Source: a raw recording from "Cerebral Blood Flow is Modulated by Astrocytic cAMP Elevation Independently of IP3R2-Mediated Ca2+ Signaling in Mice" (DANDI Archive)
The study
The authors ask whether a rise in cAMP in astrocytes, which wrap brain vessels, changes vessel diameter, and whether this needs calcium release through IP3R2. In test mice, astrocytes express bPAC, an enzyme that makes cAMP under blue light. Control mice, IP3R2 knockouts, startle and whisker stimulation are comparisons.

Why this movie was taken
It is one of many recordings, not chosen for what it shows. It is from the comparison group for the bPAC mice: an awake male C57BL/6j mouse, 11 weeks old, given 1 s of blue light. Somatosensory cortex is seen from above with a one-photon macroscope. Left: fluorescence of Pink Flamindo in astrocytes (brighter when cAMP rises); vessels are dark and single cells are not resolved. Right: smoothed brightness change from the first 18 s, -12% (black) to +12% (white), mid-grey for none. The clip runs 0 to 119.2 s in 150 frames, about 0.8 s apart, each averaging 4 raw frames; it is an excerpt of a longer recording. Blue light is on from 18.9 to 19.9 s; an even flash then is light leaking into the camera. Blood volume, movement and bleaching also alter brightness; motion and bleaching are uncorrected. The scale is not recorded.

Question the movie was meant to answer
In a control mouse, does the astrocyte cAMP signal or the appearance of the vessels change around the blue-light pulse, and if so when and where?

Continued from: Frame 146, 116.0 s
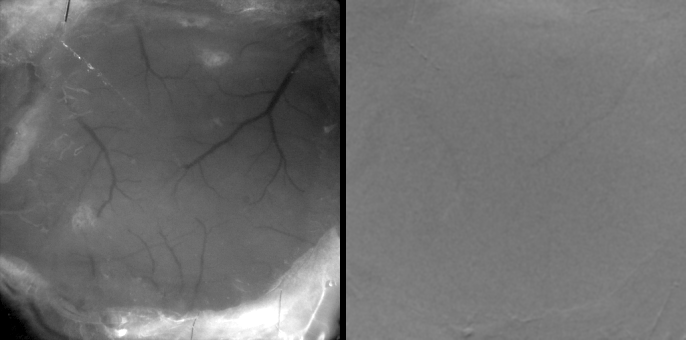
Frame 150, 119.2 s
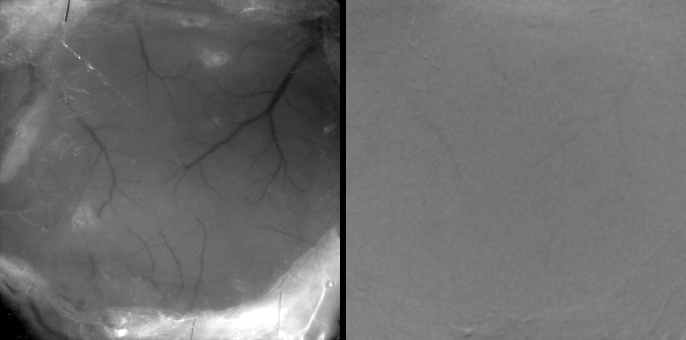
The surface vessels again hold slightly more blood than at baseline as the clip ends, probably a small continuation of the overshoot already under way. Dark traces are clear on the left tree by 119.2 s and fainter on the far trunk, upper tree and thin lower vessels. The lower end of the left tree is instead faintly pale from 116.8 to 118.4 s while its upper part stays dark, as also happened at about 50 s. Opposite signs along one tree are hard to explain by uniform smooth muscle relaxation; a local change in that branch is possible, and the brain shows no fresh displacement to account for it. No vessel visibly widens.

The tissue between vessels stays about 0.9% below baseline, as bleaching alone might leave it, so astrocytes show no cAMP rise 99 s after the pulse. Across the clip, no lasting cAMP signal follows the light, as expected without bPAC. The vessel changes begin before the pulse and recur long after it, which favours spontaneous fluctuation, though one trial cannot exclude a small light effect.

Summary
Astrocytes tile the cortex and wrap its vessels, and Pink Flamindo reports their pooled cAMP. Blood dims this signal because haemoglobin absorbs light, so vessel content and cAMP are mixed in it. Until about 16 s, tissue and vessels stayed near baseline apart from brief dark vessel traces at 7.2 and 9.6 s. From 16.8 s, before the blue pulse, the surface vessels paled and lost up to about a fifth of their dark contrast, probably through lower blood content. Movement and blurring were too small to cause it. The flash hid the biology at 19.2 s, and the broad glow at 20.0 s matched leftover light. At 20.8 s the tissue was still 1.7% above baseline, falling to 0.7 to 1% until 23.2 s. The vessels stayed pale to 22.4 s and were darker than baseline in several trees by 24.0 s. Further pale episodes, each followed by some darkening, came at about 53 s, 88 s and 104 to 113 s, with smaller swings between. Tissue and vessels mostly changed together, on top of a slow decline of about 1% that fits bleaching. No vessel clearly changed width, and no astrocyte cAMP rise built or persisted.

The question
The movie answers it for cAMP and partly for vessels. The astrocytes show no lasting cAMP rise after the light: the tissue is slightly high for about 4 s, is near baseline by 24.0 s apart from a brief 1% rise at 28.8 s, and then drifts slightly below it. For comparison, in a bPAC mouse recorded the same way the tissue rose by about 14% and stayed up for over a minute, so a response of that kind would have been seen here; one of around 1% could be masked by blood or bleaching. The vessels do change appearance around the pulse, along the trunk and several trees, but this starts at 16.8 to 17.6 s, so light did not trigger it. The darkening from 24.0 s follows the pulse, yet similar pale-to-dark sequences later needed no light, and a second recording of this mouse shows no paling before or just after its pulse but similar pale episodes at other times. One trial cannot exclude a small light effect, since strong blue light alone can dilate surface arterioles (PMC5290324).

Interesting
1. Pale-to-dark vessel sequences recur at about 17 to 31 s, 53 to 57 s, 88 to 90 s and 104 to 116 s. They could follow bouts of movement or arousal: running in other mice first lowers and then raises haemoglobin in large draining veins (PMC11931294). Brief arousal need not raise cAMP, as air puffs did not raise it significantly in astrocytes (PMC6981284). Confidence is moderate that these are changes in blood and low on the trigger. Pupil, whisker and wheel recordings with two-photon diameter measurements would test this.

2. The trees refill in order: the left tree, thin lower vessels and far trunk lead the trunk's root and the upper tree at about 24 s and again at 113.6 s. Arteries and veins, or separate territories, may behave differently. Confidence is low to moderate. Dye-bolus arrival times could identify vessel types.

3. A small patch by the trunk's far tip stays up to 0.4% brighter than its surroundings after the flash and fades out by about 25 s. It was already about 0.2% brighter before the pulse, so blood may explain part of it; a brief effect of blue light on the mApple-based sensor (PMC11095934) or a tiny cAMP rise are alternatives. Confidence is low. Repeated trials and a cAMP-insensitive version of the sensor would separate these.

